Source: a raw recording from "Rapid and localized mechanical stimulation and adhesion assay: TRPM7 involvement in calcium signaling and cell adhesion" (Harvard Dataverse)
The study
The authors built a device that briefly vibrates the gel beside a cell with a glass probe (about 207 Hz), and used it to study calcium signalling in human umbilical vein endothelial cells (HUVECs) when gel adhesion or the ion channel TRPM7 is altered.

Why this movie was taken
It belongs to the series comparing TRPM7 siRNA with non-targeting siRNA. This cell received TRPM7 siRNA, meant to lower TRPM7, 2 days earlier; it sits on fibronectin-coated 20 kPa polyacrylamide at 37 °C. Left: DIC. Right: same field, YPet/ECFP ratio of the Cameleon calcium sensor (higher = more calcium; log scale, blue ≤1.5, cyan 2.0, green 2.7, yellow 3.7, red ≥5); brightness follows sensor fluorescence, and colour in dim areas is unreliable. Widefield, 40x; pixel size not recorded. 31 unevenly spaced frames over 844 s. Stimuli were logged between frames 7 and 8 (180-275 s) and frames 19 and 20 (511-620 s); imaging was paused, so the vibration is not filmed, and probe position is not logged. Fluorescence was smoothed and background-subtracted; no bleach or drift correction.

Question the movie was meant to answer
Does the calcium ratio in this cell change after each stimulus, and if so where and for how long?

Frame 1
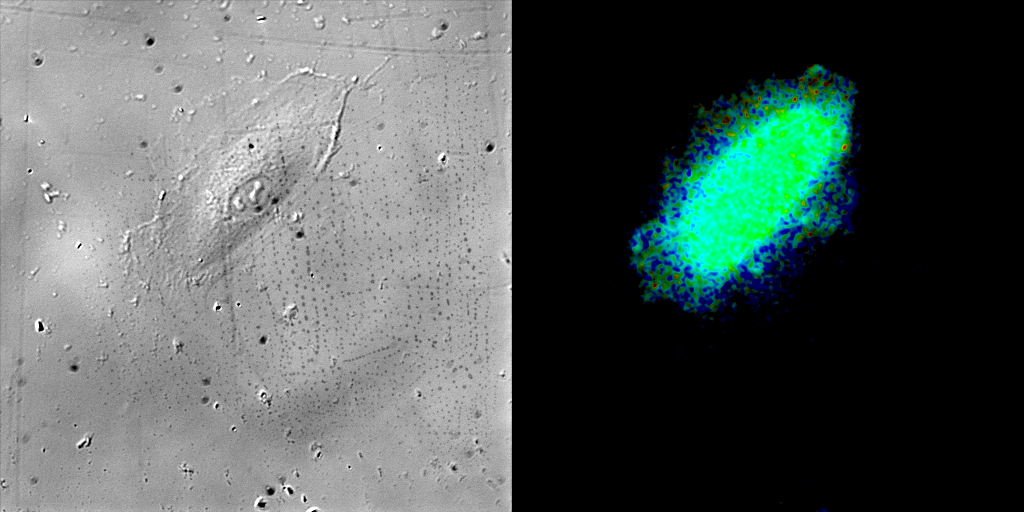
This is a single endothelial cell, spread through integrins on fibronectin over a compliant gel. Its cytosolic calcium is normally held near 100 nM by pumps in the plasma membrane and ER, against a gradient of roughly ten-thousand-fold from outside. Pulling on the gel should load the adhesions and the actin attached to them. In other endothelial work, such force opens calcium-permeable channels, and IP3-triggered ER release can amplify the entry. TRPM7, a channel fused to a kinase that passes calcium and magnesium, is one candidate. The siRNA should have lowered it, though nothing here shows how far. Cameleon reports the outcome: calcium-bound calmodulin folds onto its target peptide, raising FRET from ECFP to YPet.

Before any stimulus, the cell looks intact and at rest. It is elongated and well spread, with a nucleus containing prominent nucleoli, granular cytoplasm around it, and thin lamellae ending in ridged, possibly ruffling margins. The ratio across the thick cell body is fairly even, about 2.0–2.7, with no local hotspot, so calcium is probably at baseline, though one frame cannot prove that. It is slightly higher toward the end with the sharp ridged margin, which could be a small calcium difference or uneven background subtraction. The speckled extremes over the thin periphery reflect sparse sensor, not calcium microdomains.

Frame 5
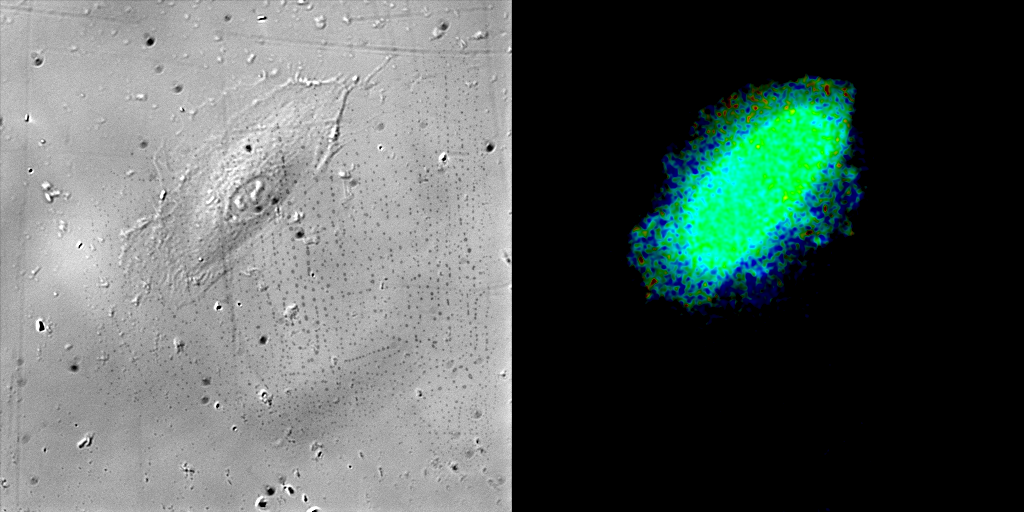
The cell is holding its calcium nearly steady before the first stimulus, with pumps and leak apparently close to balance. Across five samples the ratio over the cell body stays near 2.2–2.4, with no wave, hotspot or sustained large rise, which strengthens the earlier reading of a resting baseline. Samples 30 s apart could still miss a brief spike. The slightly higher ratio toward the sharply ridged end persists in every frame, so it isn't random noise, but a fixed background or optical offset would persist too. The lift in the last sample is only about 2%, yet it is larger than the scatter of the first four and spans the whole body, so it is a small general shift, biological or optical, rather than a signal from the ridged end.

The edges are less quiet. The arched margin at the ridged end pulls back a little and flattens, and the opposite lamella's thick ridge thins, while nucleus and cell body stay in place. This is probably ordinary actin turnover, with ruffles forming and collapsing between adhesions. It proceeds without a matching local change in calcium, though local signals in the thin margin would be hidden by the sparse sensor.

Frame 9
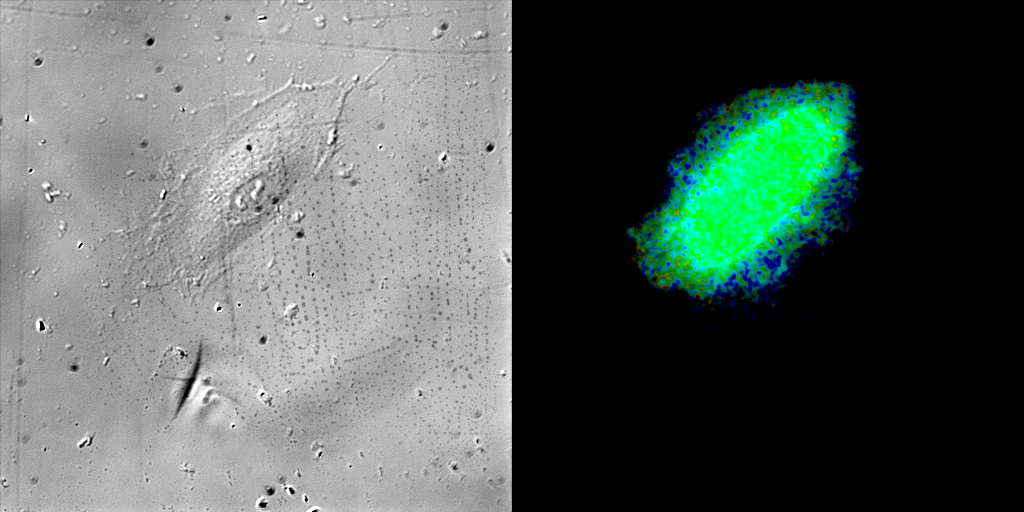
The cell has answered the first stimulus with a modest, mostly local calcium rise at the end nearest the disturbed gel. A crease or tear, presumably left by the probe, appears just beyond that end between frames 7 and 8, so the true gap there is 95 s (180 to 275 s) and onset and peak are unseen.

In the first frame afterward, the near end of the body rises by about 20%, from about 2.15–2.25 to 2.6, and approaches 3 only at its thin tip. The rise fades with distance to about 2–3% at the far end, reversing the resting gradient. Only 6 s later (281 s, label 225 s) more than half of the near-end rise is gone, while the body stays a few percent above its starting level. A uniform background or focus shift would not make such a graded, quickly fading rise. Calcium entry near loaded adhesions followed by pumping would fit. In other HUVECs on such gels most responses spread over the whole cell, and they became mainly local when ER release, PLC or myosin light-chain kinase was blocked [PMC3203865], so this cell may have had entry with little ER amplification. Residual TRPM7 or other channels could carry it.

The near lamella also rearranges its ridges and spurs, and its outer corner sits about 3 µm further in than before the pause. Nucleus and body stay put, so the cell remains attached.

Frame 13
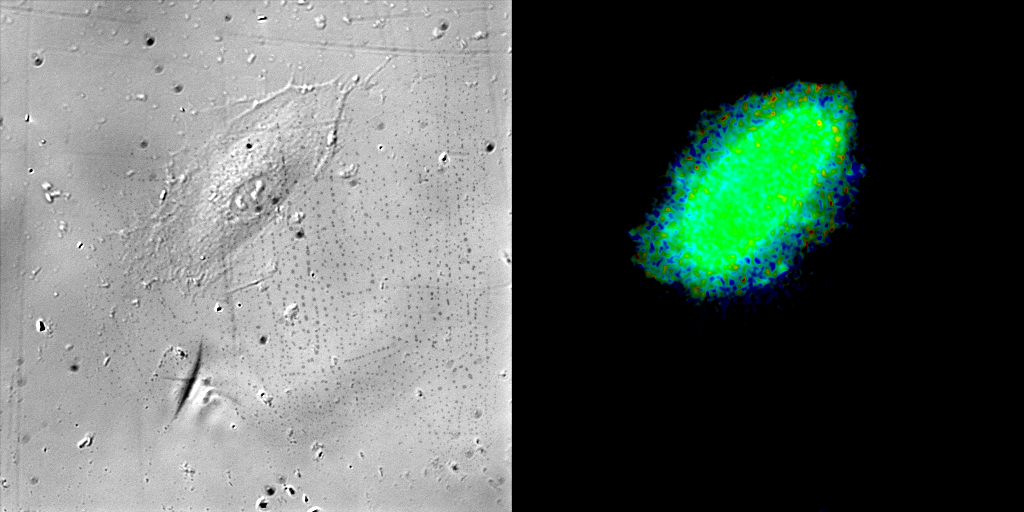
The cell clears most of what remained of the first response within about 20 s: entry and extrusion come close to balance again, with no second wave or returning hotspot at the end near the damaged gel. The first four of these five samples are only 6–8 s apart (281–301 s), and through them the near end sinks further toward its resting level while the body settles near 2.35–2.4, slightly above where it began. This fits a brief response that pumps mostly cleared rather than sustained store-operated entry, although it can't separate TRPM7 from other routes. Thirty seconds later, in the last sample (331 s, label 338 s), the whole body steps up together by about 5%, to about 2.5, with no bias toward the stimulated end. That could be a small global rise, but a single even shift could equally be a focus or background change.

The actin-rich margin is clearly active. In that last sample a sharp new ridge stands on the flank toward the disturbed gel, probably a lamella or ruffle pushing out. A small patch of sensor signal at its tip suggests local thickening, not necessarily higher calcium. The outer corner of the near lamella creeps inward by another micrometre or so. The nucleus and the far spike-like process hold their places, so the cell stays attached.

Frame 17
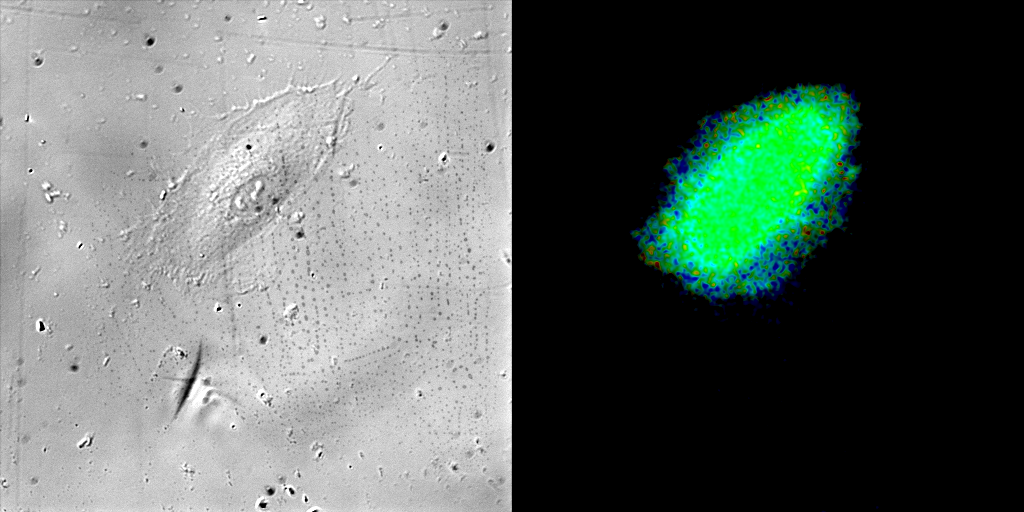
The cell keeps the slightly higher calcium ratio it reached at 331 s, so that body-wide step was not a single-frame flicker, though it did not grow into a second response. The ratio over the body wavers by only about 2%, between 2.45 and 2.5, staying roughly 4–6% above its level just before the step and above the pre-stimulus baseline, with no wave and no renewed hotspot at the end near the damaged gel. A small shift in the balance of leak and pumping could do this. Transmitted-light brightness has been drifting since about 293 s, so an optical or background cause is at least as likely.

The actin edge keeps remodelling. The sharp ridge on the flank toward the gel damage persists to 361 s, then flattens by 391 s, and the sensor patch at its tip fades with it. This supports a transient ruffle whose local thickness made that patch. The outer corner of the near lamella withdraws steadily, by about 3 µm over these two minutes, and the arched margin starts to move inward and becomes more scalloped. Weakening adhesion or actomyosin pulling at those edges would explain this, while the nucleus stays put.

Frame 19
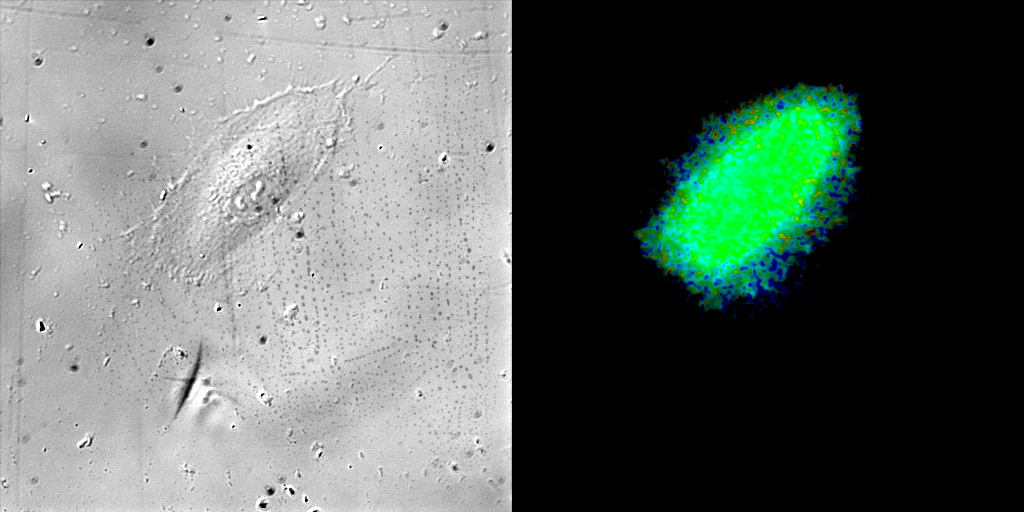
The cell stays at its between-stimulus calcium level, which makes this the last baseline before the second vibration. The ratio over the body stays near 2.45–2.5 at 481 and 511 s, with no wave and no revived hotspot at the end near the damaged gel. The small bright flecks along one flank lie where the cell thins and sensor is sparse, so they are weak evidence for local calcium entry. Leak and pumping therefore look balanced, and any second response should be judged against this level rather than the slightly lower one at the start.

The edge keeps remodelling without a resolvable calcium change in the body. The long fold along the flank of the far end has softened, probably a ruffle collapsing as its actin turns over, and a thin new edge lies just outside it. The outer corner of the near lamella is still withdrawing and now lies about 9 µm inside its position before the first stimulus, so adhesions there are being released or lost. The nucleus and far spike hold position, so the rest of the cell is still anchored.

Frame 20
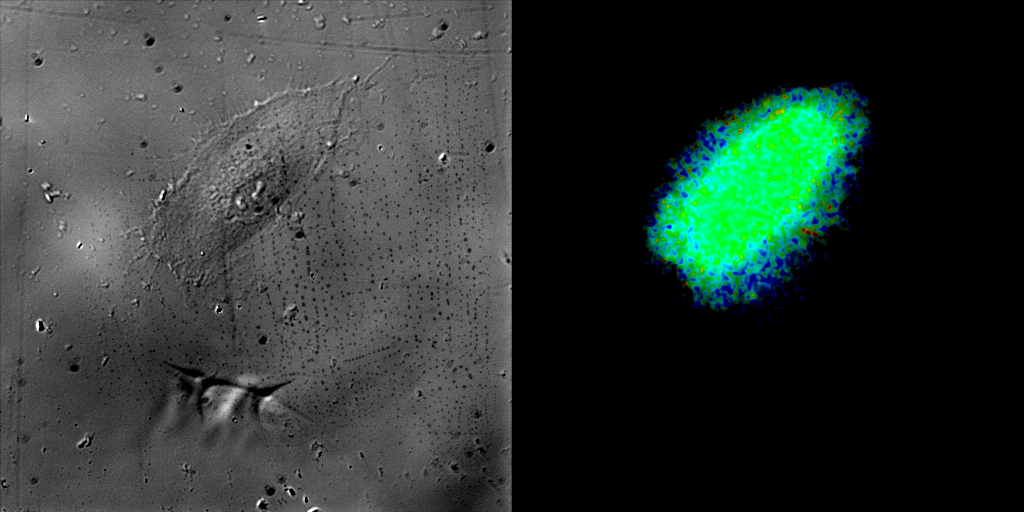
The cell shows no calcium rise in the first frame after the second stimulus. The crease in the gel beyond the near end is now wider, reoriented and flanked by folds, so the logged vibration falls here and about 109 s separates these frames, not 29. The body ratio is about 2.4, some 2–3% below the frame before, with no hotspot at the near end, unlike after the first stimulus. A response may have risen and been pumped away unseen, although the first one was still visible when imaging resumed. A weaker stimulus at the cell, desensitised channels or partly empty stores could also explain this; low TRPM7 alone would not explain the difference between stimuli.

The outer corner of the near lamella lies only 1–2 µm further in than before the pause. Most of its withdrawal happened between the two stimuli, so this vibration need not have caused it. Fine threads now run outward from that corner onto the gel, probably retraction fibres still held by adhesions; changed DIC contrast may have made them easier to see. The lower part of the near lamella has not withdrawn, and the far flank has spread outward by 2–3 µm, so the cell is shifting its edges rather than contracting as a whole. The nucleus and far spike remain in place, so the cell is still attached.

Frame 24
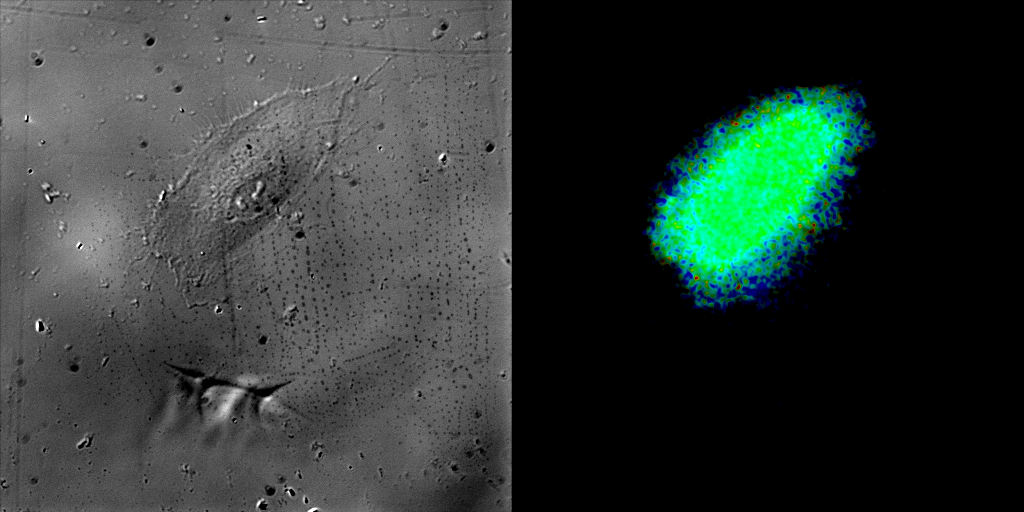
The cell keeps its calcium near or slightly below the pre-stimulus level in the first half minute after imaging resumes, so no early delayed wave appears. These samples run only from 8 to 28 s after the first post-stimulus frame (true times 628–648 s). The body ratio stays at about 2.4, and the end near the damaged gel never becomes a hotspot. That is too short to judge slow store-operated entry, and a brief rise during the pause could already have been cleared by the pumps. Low TRPM7 remains only one possible reason for the quiet response.

The near margin is still remodelling, and quickly: within about 14 s of the first post-stimulus frame a crisp, angular ridge stands along the lower near lamella where only a faint rim was clear at first, and it persists through the last of these frames. Sensor signal already reached about as far, so renewed actin assembly is probably lifting or thickening an existing edge into a ruffle rather than covering new ground. The neighbouring withdrawn corner now holds still, with its threads in place. The nucleus and far spike stay put, so the cell remains anchored.

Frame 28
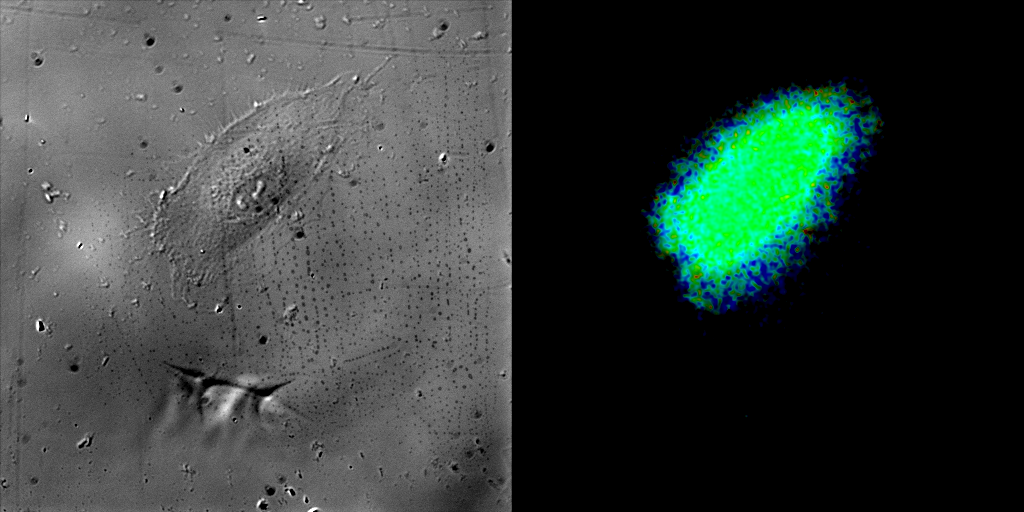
The cell keeps calcium slightly below its pre-stimulus level, so pumping and leak still look balanced and no late second response appears. The body ratio stays near 2.4 in every sample, with no wave and no sustained rise at the end near the damaged gel. The quiet record now extends about 134 s after imaging resumed (true time 754 s). It makes a slow, store-driven response less likely, but says nothing about a brief rise during the pause, or about TRPM7's share.

The actin-rich margin changes while calcium does not. The angular ridge on the near lamella is already breaking up in the first of these frames and has lost its outline by 694–724 s; a new rim starts to form by 754 s. Sensor signal reaches as far as before or slightly further, so these are probably ruffles disassembling and reforming at an edge that holds or creeps outward, rather than the lamella withdrawing. The fold along the far flank fades as that flank spreads outward by roughly 3 µm, probably lamellar protrusion. The nucleus and far spike hold position, so adhesion persists.

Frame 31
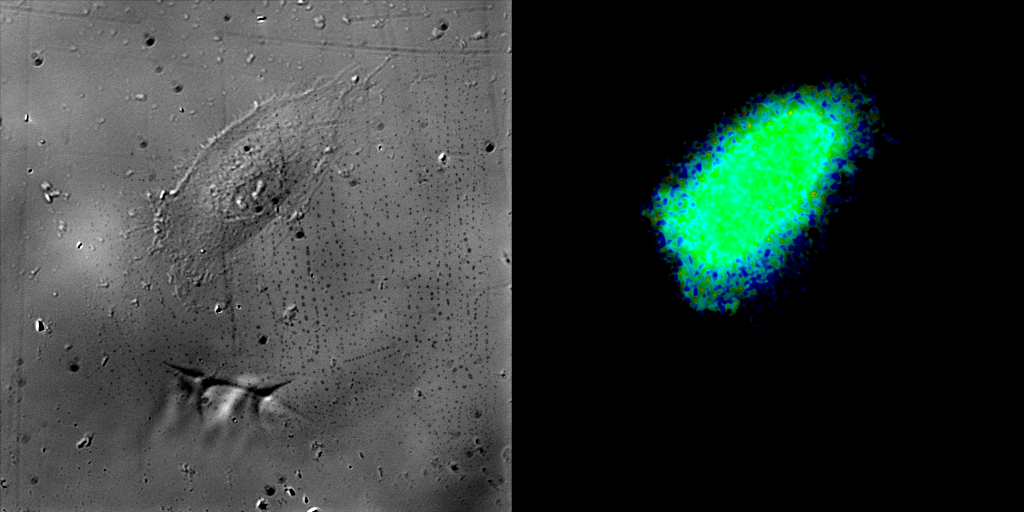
The cell ends the recording with calcium slightly below its pre-second-stimulus level, so leak and pumping stay balanced. The body ratio is around 2.35–2.4 in each new sample, with no wave or renewed hotspot at the end near the damaged gel. About 220 s of quiet now follow the second vibration, which makes delayed store-operated entry unlikely.

Actin remodelling continues without a resolvable calcium change. The near lamella regains a sharp, angular edge at 784 s (label 788 s), which breaks up over the next two frames. Sensor signal still reaches as far, so this was probably another ruffle rising and collapsing rather than withdrawal. The arched margin keeps drawing inward and leaves a fringe of fine spikes, probably retraction fibres, while the far flank on the other side of the spike stays spread. The cell is therefore probably moving its footprint from one flank to the other, with nucleus and far spike in place.

Overall, this cell showed one small, brief, mostly local rise at the near end after the first stimulus and none detectable after the second. Unseen peaks, unknown knockdown and no control cell here mean neither outcome can be assigned to TRPM7.

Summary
A HUVEC holds cytosolic calcium low by pumping against leak. Gel deformation should load its integrin adhesions and actin, potentially opening calcium-permeable channels, with ER release amplifying entry.

Before stimulation (0–180 s) the cell's body ratio stayed near 2.2–2.4, lowest at the end later facing the gel damage. After the first vibration (frame 8, label 197 s, true time 275 s) that end rose by about 20%, to about 2.6 and nearly 3 at its thin tip, while the far end rose by only 2–3%. More than half of this was gone 6 s later and most within 20 s, which fits brief local entry followed by pumping. At 331 s the whole body stepped up by about 5% and stayed there until the second vibration. From frame 20 (label 535 s, true time 620 s) to 844 s the ratio was about 2.4, with no rise visible.

The cell's margin ruffled throughout, including before stimulation. The outer corner of the near lamella was nearly still at first, then withdrew about 9 µm between 180 and 511 s and stopped by about 620 s. Later the arched flank drew in while the far flank spread. Nucleus and far spike held position, so the cell stayed attached.

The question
The movie answers this partly. After the first stimulus the ratio rose, mainly at the end nearest the gel damage and slightly across the body. Frames 7–12 show this (true times 180–301 s). The rise was halved within about 6 s of the first post-stimulus frame and nearly gone after 20 s. Onset and peak fell in the pause, so total duration is unknown. Its graded, fading shape argues against a uniform background or focus shift.

After the second stimulus no rise is detectable in frames 20–31, compared with frames 18–19, for about 220 s. A brief response during the roughly 109 s pause cannot be excluded. Nothing can be assigned to TRPM7 without a knockdown measurement and many cells: of two non-targeting recordings from the same dataset, one rose by roughly 50% and the other by only 2–3%.

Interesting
1. The first response was local. In other HUVECs most vibration responses are global, and become mainly local when ER release, PLC or myosin light-chain kinase is blocked [PMC3203865]. This cell may have had entry with little ER amplification, or a weak stimulus. Moderate confidence in the pattern, low in the cause; test with ER-calcium imaging and PLC inhibition in matched cells.

2. The near corner's withdrawal spans the first stimulus and the interval after it, at roughly 1.7 µm per minute, and contributes only 1–2 µm across the second pause. It may follow the local calcium rise through actomyosin contraction, or adhesion loss, or be spontaneous repolarisation, since other edges later advance. The withdrawal is fairly certain, its cause is not. Test with labelled paxillin and actin, traction microscopy, a ROCK inhibitor and unstimulated cells.

3. The second vibration left larger gel damage yet no visible calcium rise. Desensitised channels, partly empty stores, different force at the cell or a missed peak could explain this. The body-wide step at 331 s complicates the baseline and may be optical, because transmitted-light brightness drifted from about 293 s. Low confidence; test by imaging during repeated, bead-tracked stimuli at varied intervals, with calcium-free medium, store depletion and a calcium-insensitive FRET control.

